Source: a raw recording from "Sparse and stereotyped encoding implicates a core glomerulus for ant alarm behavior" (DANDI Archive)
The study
The authors use two-photon calcium imaging of the antennal lobe, the brain's first smell centre, in living clonal raider ants (Ooceraea biroi) to ask how alarm pheromones are represented across glomeruli and how alike this is between individuals. Alarm pheromones, general odorants and a paraffin oil control were tested.

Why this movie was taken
It is one of many recordings, here with the general odorant isopropanol (undiluted), in a worker 92-99 days into adulthood from the unilateral alarm pheromone experiment. Olfactory sensory neurons express GCaMP6s (ObirOrco-QF2, 15xQUAS-GCaMP6s; the line also carries ie1-DsRed); their axons brighten as calcium rises. Right antennal lobe; up is lateral, right anterior, though the picture may be rotated or mirrored. Left: fluorescence. Right: largest dF/F among planes against the first two volumes, black 0% or less to white +150%; falls are not shown. Maximum projection of 8 of 33 planes, 15 um apart, 35-140 um deep, so depths are merged. 40 frames, about 1.2 s apart, 0 to 47.18 s; odour 2.3 to 7.3 s. Pixels 0.385 µm. Sideways shifts were cancelled per plane; depth drift and bleaching were not corrected, and movement can cause speckle, patches or bright edges at right. It was not chosen for what it shows and may be uneventful.

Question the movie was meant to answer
Does calcium in the sensory axons change around isopropanol delivery, and if so where, when and for how long, as distinct from movement or drift?

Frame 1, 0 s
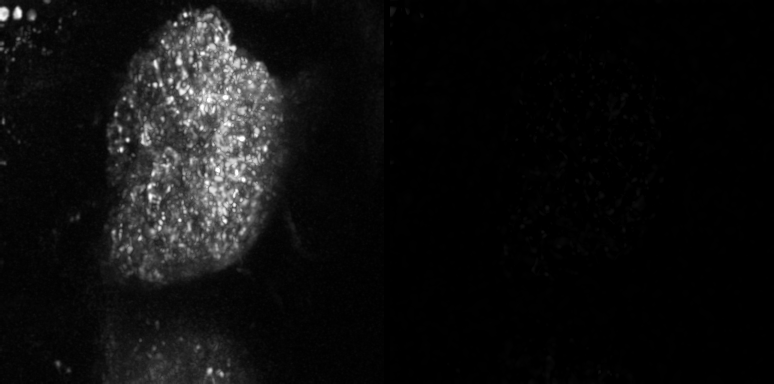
The oval body is the right antennal lobe, where olfactory sensory axons from the antenna end in glomeruli, the knots of neuropil in which they synapse onto projection neurons and local interneurons. In insects generally, neurons sharing an odorant receptor converge on the same glomerulus, and clonal raider ants have around 500 of them, so an odour's identity can be carried by which glomeruli become active. Receptors paired with Orco form odour-gated cation channels in the antenna; the resulting spikes open calcium channels in the axon terminals, where GCaMP6s brightens. Because the sensory neurons carry the sensor, the signal reports input to the lobe rather than its output.

At rest, before isopropanol arrives at 2.3 s, the axons already show densely packed bright grains and loops across the lobe, reflecting sensor abundance and resting calcium together, with glomeruli from several depths overlaid. This brightness alone does not show firing. The dF/F map holds only faint scattered specks, as expected for a volume that belongs to its own baseline, and no glomerulus-sized patch stands out. The dimmer tissue medial to the lobe cannot be identified here. The test is whether particular glomeruli rise together after odour onset, then recover.

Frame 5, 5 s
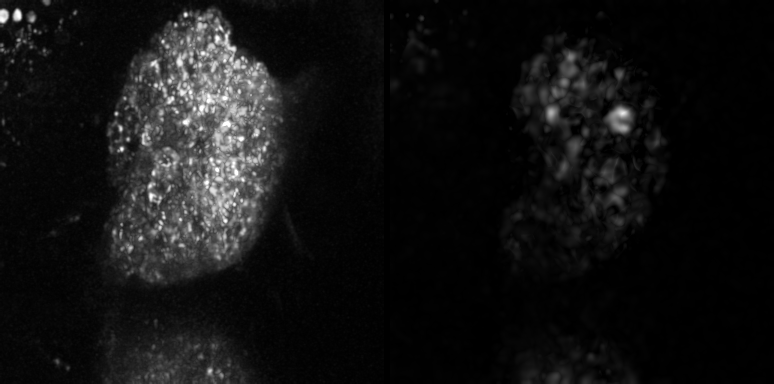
Sensory axons across most of the antennal lobe begin to gain calcium now, and at two sites they do so far more strongly. Through 3.6 s the lobe stays almost quiet. By 4.8 s, about 2.5 s after nominal onset, a compact, glomerulus-sized patch in its anterolateral part and a smaller one posterior to it reach about 75% dF/F, against a lobe average of 11%. That fits spikes opening calcium channels in the terminals of neurons with shared receptors; the lag may include odour travel to the antenna.

The weaker rise is probably mostly sensory input too. In this one step about four fifths of the lobe brightens by over 5% and almost none dims, whereas a change in depth should darken some neuropil as it brightens the rest. In two alarm-pheromone recordings from this ant, under a tenth of the lobe brightened so in the same interval. Concentrated isopropanol often activates the lobe very broadly in young clonal raider ants, though not in two-month-old ones (PMC11265976); this ant is older, but its odour is undiluted. One faint central spot appeared at about 2.4 s, probably too early for the odour, and persists.

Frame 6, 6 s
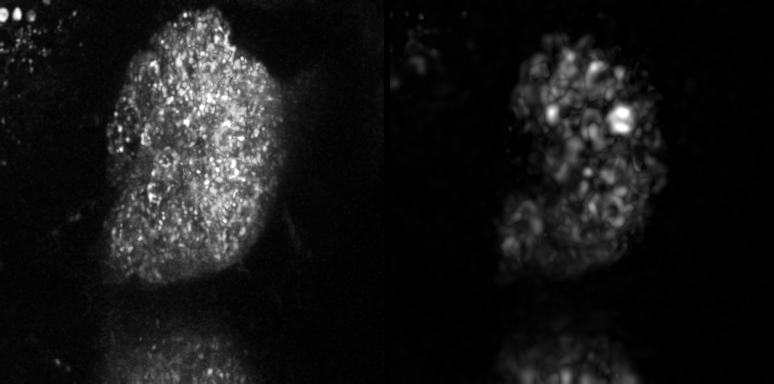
Calcium is still building in the terminals of the strongly driven sensory axons as isopropanol delivery continues. The anterolateral patch and its smaller posterior neighbour have brightened without moving, and the first already reaches the top of the dF/F scale in two adjoining spots. A steady position and a second consecutive rise favour sustained receptor input over a one-volume jolt. GCaMP6s smooths fast changes, so firing could already have levelled off while its signal still climbs.

Weaker input is spreading across the lobe: its average dF/F doubles to about 23%, and the share above 30% grows from 7% to about a quarter, notably near the lateral edge, in the centre and at the posteromedial corner. Several rises form rings or arcs. In other insects such as honeybees, sensory axons end mainly in the glomerular rim, so these could be weakly activated glomeruli, though small depth shifts can sharpen such outlines. The granular tissue medial to the lobe rises in step, so it probably also contains responding sensory axons, perhaps those of the left antennal lobe.

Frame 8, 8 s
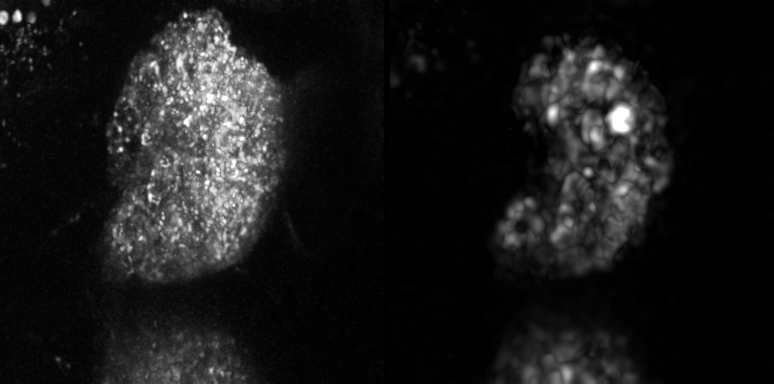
Calcium remains high in the terminals of the most strongly driven sensory axons about 1.2 s after isopropanol delivery nominally ended, and in the anterolateral patch it is still rising. Its two bright spots have merged at the top of the scale, which hides any further rise, while the patch stays confined to roughly one glomerulus, about 11 µm across. The smaller posterior neighbour, about 5 µm across, has stayed near 116% since 6 s, perhaps because its axons receive weaker input or adapt sooner. The absence of decay does not count against an odour response, since the odour may reach and leave the antenna late.

A paired patch between these two has strengthened in place to about 85% and is probably a weaker third input. The broad response has also grown, to an average of 30% across the lobe, with over four fifths of its area brighter than before the odour and only 2% dimmer. Such one-sided brightening, shared with the tissue medial to the lobe, fits widespread firing better than a depth shift. Movement may still reshape individual rings and arcs, including the posteromedial one.

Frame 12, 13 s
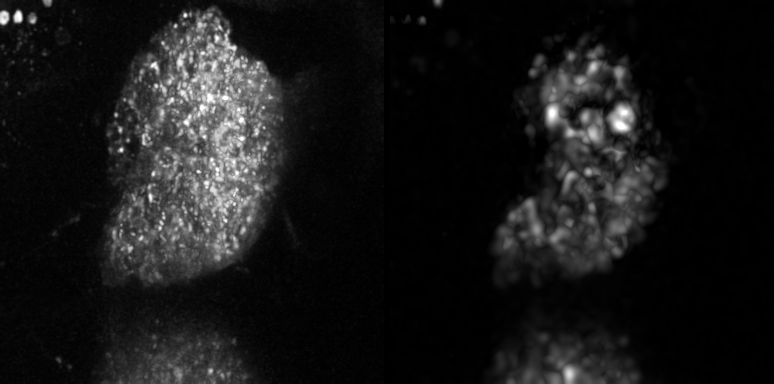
The strongest sensory input is easing only slowly, about 6 s after isopropanol nominally ended. The anterolateral patch drops from its fully saturated peak by 9.7 s, when a dimmer centre reappears, then declines gently to about 110% by 13 s in the same glomerulus-sized spot. GCaMP6s releases calcium with rates of about 1 to 5 per second at room temperature (PMC5138832), so the sensor alone cannot hold the signal up; its axons are probably still firing, perhaps because odour lingers at the antenna.

The posterior patch instead brightens again, peaking at about 136% near 12 s, so its terminals follow a slower time course. The paired patch persists, still probably a weaker input. Across the rest of the lobe the average stays near 26%, and the tissue medial to it also holds its level, so the broad response is outlasting delivery too. In the latest volume the posteromedial ring breaks up, a new bridge appears toward the paired patch and beads outside the lobe show up in dF/F, so some local movement is likely on top of the calcium signal.

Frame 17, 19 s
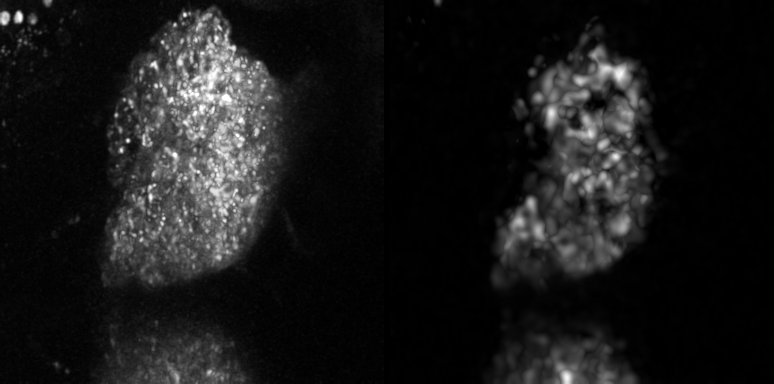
The sensory axons that responded most strongly are now losing calcium, while the weaker, lobe-wide response holds. The anterolateral patch dims most steeply between about 14.5 and 15.7 s, then more gradually, and by 19 s it is a mottled, moderate patch in the same place at about 66%. The posterior patch holds up longer and weakens mainly in the last few volumes, to about 110%, consistent with its later peak. Firing in both sets of terminals is probably subsiding, with the second set lagging, though recovery is incomplete about 12 s after odour offset. Axial drift could also have carried part of either glomerulus out of the sampled planes.

The bridge beside the paired patch is brightest from about 14.5 to 17 s, then fades. Meanwhile the lateral rim, central grains and posteromedial corner strengthen as the resting grains rearrange, lifting the lobe average only from 27% to about 32%. With roughly equal areas brightening and dimming over this interval, these local gains could be depth shifts on a broad signal that is otherwise sustained, or slower odour input to weakly responding glomeruli.

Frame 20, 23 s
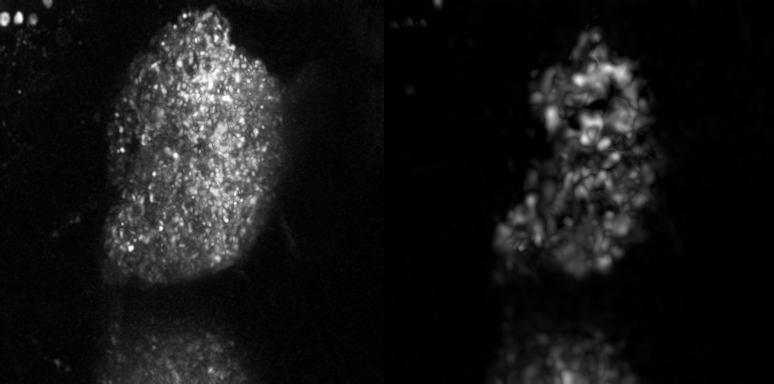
The sensory response is now subsiding across the lobe, about 16 s after isopropanol nominally ended. Its average dF/F falls from 32% to about 25%, and the posteromedial corner and the tissue medial to the lobe dim together, as they should if widespread firing is ending. The posterior patch continues its slow decline to about 97%, still bright and compact. The anterolateral patch brightens slightly at 21 and 22 s, then returns to the mottled, moderate level it had at 19 s, a wobble too small to count as renewed firing. Lingering odour could keep weak input going at both.

The site between them rearranges into a bright cluster around a small ring while its overall signal barely changes, so this is redistribution among terminals in the sampled planes, not newly recruited input. In the latest volume the resting grains shift briefly and beads outside the lobe reappear faintly in dF/F, so a small movement adds to the fall seen in this one volume.

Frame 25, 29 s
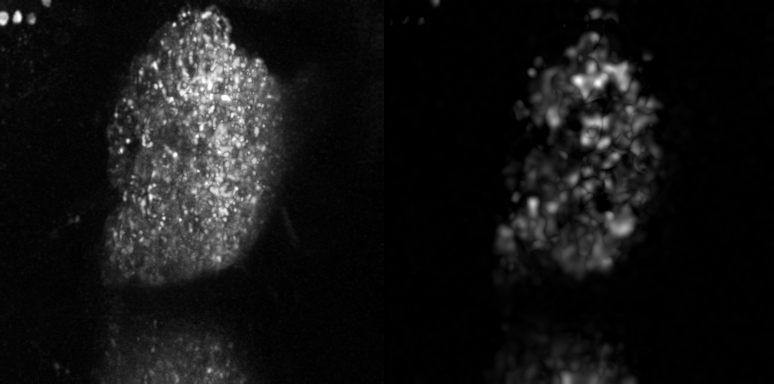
Calcium in the two most strongly driven sets of axons is falling together. The anterolateral patch drops between 24 and 25 s and breaks into fragments averaging about 30% by 29 s. The posterior patch declines steadily to about 69% but keeps a compact core. About 22 s after isopropanol nominally ended, this fits input that is subsiding, although neuropil leaving the sampled planes could add to the loss.

The cluster between them fades only slightly, keeping its small ring. The lateral rim, one anteromedial patch and one posteromedial spot brighten, while dark gaps widen beside some of them, so local shifts in depth now shape the finer pattern. The lobe as a whole still stands about 23% above its starting level, with the tissue medial to it down to about 10%. Grains jump and specks appear beyond the lobe's edge in the latest volume, which looks more like a brief movement than a slow drift that could account for the lobe-wide signal.

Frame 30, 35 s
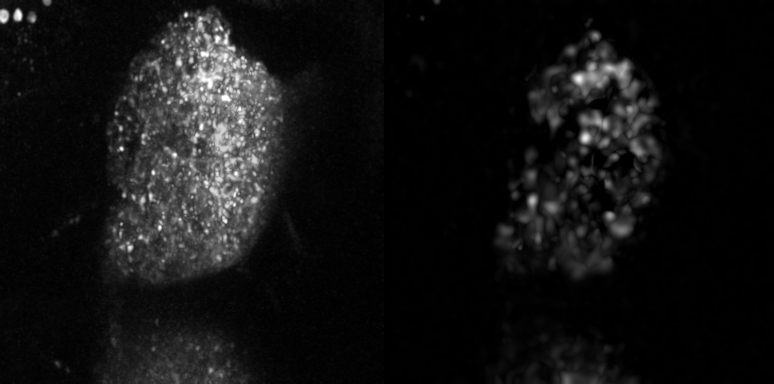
The two most strongly driven sets of sensory axons show no renewed calcium rise of note about 28 s after isopropanol nominally ended. The anterolateral site remains a few weak fragments that fluctuate around 30 to 40%, and the posterior patch fades further to about 41%, losing most of its compact core by 35 s. The lobe average falls from 23% to about 17% and the tissue medial to the lobe dims as well, so the widespread response is decaying along with the strong sites. This fits odour-driven input that is winding down, although drift and bleaching leave its true return to baseline unmeasurable.

The cluster between the two sites fades slowly, but its ring persists while one bead at its posteromedial side brightens through about 33 to 34 s, then eases slightly. A single bead strengthening this late, as its neighbour on the other side of the ring dims, looks more like terminals shifting between planes than a glomerulus being recruited. Specks beyond the posterior edge vanish after 29 s, so they came from a brief movement. Much of the medial half weakens gradually, while the lateral rim stays bright.

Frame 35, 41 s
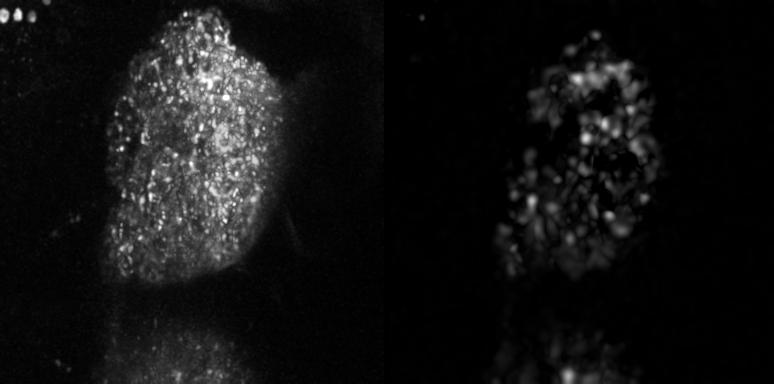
The sensory axons receive no detectable new odour drive in this interval, about 34 s after isopropanol nominally ended. The anterolateral and posterior sites keep fading, to about a quarter above their starting level, with no second rise, and the lobe average eases from 17% to 13%. Calcium left by the broad response is therefore still draining away slowly, or faint input persists.

The clearest local gain is a bead on the anterior side of the central ring, which brightens by about 36 to 39 s and holds, while the posteromedial bead stays bright. These beads could be terminals held at an altered depth; persistent calcium cannot be excluded, but the late, gradual gain fits odour input poorly. The lateral rim loses about a quarter of its signal and the anteromedial patch and much of the medial half dim too, consistent with the general decay, to which bleaching may add. A spot strengthens in the tissue medial to the lobe without any odour timing, possibly spontaneous firing or movement.

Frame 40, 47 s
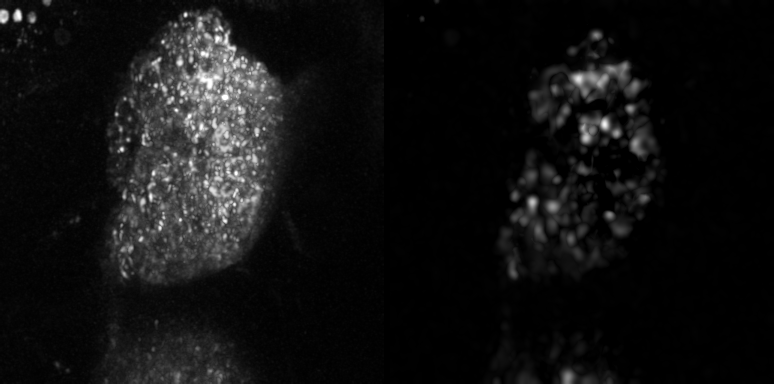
The sensory axons end the recording without another strong isopropanol-like rise: about 40 s after nominal offset, no site regains the compact, saturated signal of the anterolateral patch, which is down to about 9%, with the posterior patch near 15%. A patch at the anterior edge brightens slightly from about 45 s, and a posteromedial spot has strengthened since 44 s. Renewed spontaneous firing could do this, but the central ring's posteromedial bead breaks into smaller beads over the same volumes as resting grains rearrange, so a depth shift is more likely. The lateral rim holds at about half its dF/F, and the spot in the tissue medial to the lobe dims slightly.

Overall, the best-supported odour response is strong input to the anterolateral and posterior sites on top of weaker input across most of the lobe, all appearing by 4.8 s and outlasting delivery. The lobe still averages about 12% at the end, against about 1% or less in this ant's two alarm-pheromone recordings, so recovery may be incomplete. Drift explains many late local changes, and one trial without a solvent control cannot prove isopropanol was the cause.

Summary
Odorant receptors on the antenna drive olfactory sensory neurons, whose axons enter glomeruli of the antennal lobe. Spikes let calcium into those terminals, where GCaMP6s reports input to the lobe. In insects generally, axons sharing a receptor converge, so odour input should appear as glomeruli. Here the axons were near baseline through 3.6 s. By 4.8 s an anterolateral, glomerulus-sized site and a smaller posterior one rose strongly while most of the lobe rose weakly, probably all from isopropanol-driven firing. The anterolateral site reached the top of the scale by 6 s, peaked near 8 s, after delivery nominally ended at 7.3 s, then dimmed, most steeply near 15 s. The posterior site peaked near 12 s and declined slowly. The lobe average climbed to 30% by 8 s, stayed near 26 to 32% to about 20 s and fell to about 12% by the end. The tissue medial to the lobe rose and fell similarly and may hold sensory axons too. Local rings and beads rearranged with shifting resting structure, so drift altered the detail.

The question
The movie answers it partly. Sensory-axon calcium probably rose both at two strong sites and broadly, beginning between 3.6 and 4.8 s, during delivery, and outlasting it by many seconds. The 8 s frame shows this best: the anterolateral site is compact and saturated, against quiet at 0 s, and holds its place. The paired site between them, at about 85% then and 49% by 29 s, is probably a weaker third input. Movement explains the broad rise poorly: from 3.6 to 4.8 s about four fifths of the lobe brightened and almost none dimmed, and two alarm-pheromone recordings from this ant stayed at or below about 3% on average although their resting texture changed comparably by the end. Late changes in single beads, the posteromedial ring and the lateral rim fit depth shifts better. Of two other ants given undiluted isopropanol, one showed a few discrete sites and the other little, so the response varies. Merged depths, bleaching, hidden falls and a single trial without solvent prevent firm counts, true durations or proof of odour causation.

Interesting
1. This 92 to 99 day ant responded broadly. Concentrated isopropanol (48%) often did so in ants of 15 to 20 days but not in ones of about 60 days (PMC11265976). The undiluted dose may recruit many low-affinity receptors, or ants may differ. Confidence is moderate that the rise is calcium, low about why. A concentration series with paraffin oil trials and axial correction, using DsRed if suitably expressed, would test it.

2. The two strong sites followed different time courses: the anterolateral one peaked near 8 s, the posterior one near 12 s and faded later. Their receptor neurons may differ in sensitivity or adaptation, or terminals may be differently inhibited. Confidence is moderate to low, because saturation hides the first peak and drift could distort either trace. Repeated trials and single-plane traces would help.

3. Calcium stayed high for many seconds after delivery, longer than GCaMP6s decay predicts (about 1 to 5 per second in vitro, PMC5138832). Odour may linger at the antenna, or firing may continue. Confidence is moderate that the signal persists, low about its cause. A photoionisation detector beside the antenna with sensillum recordings would separate these.

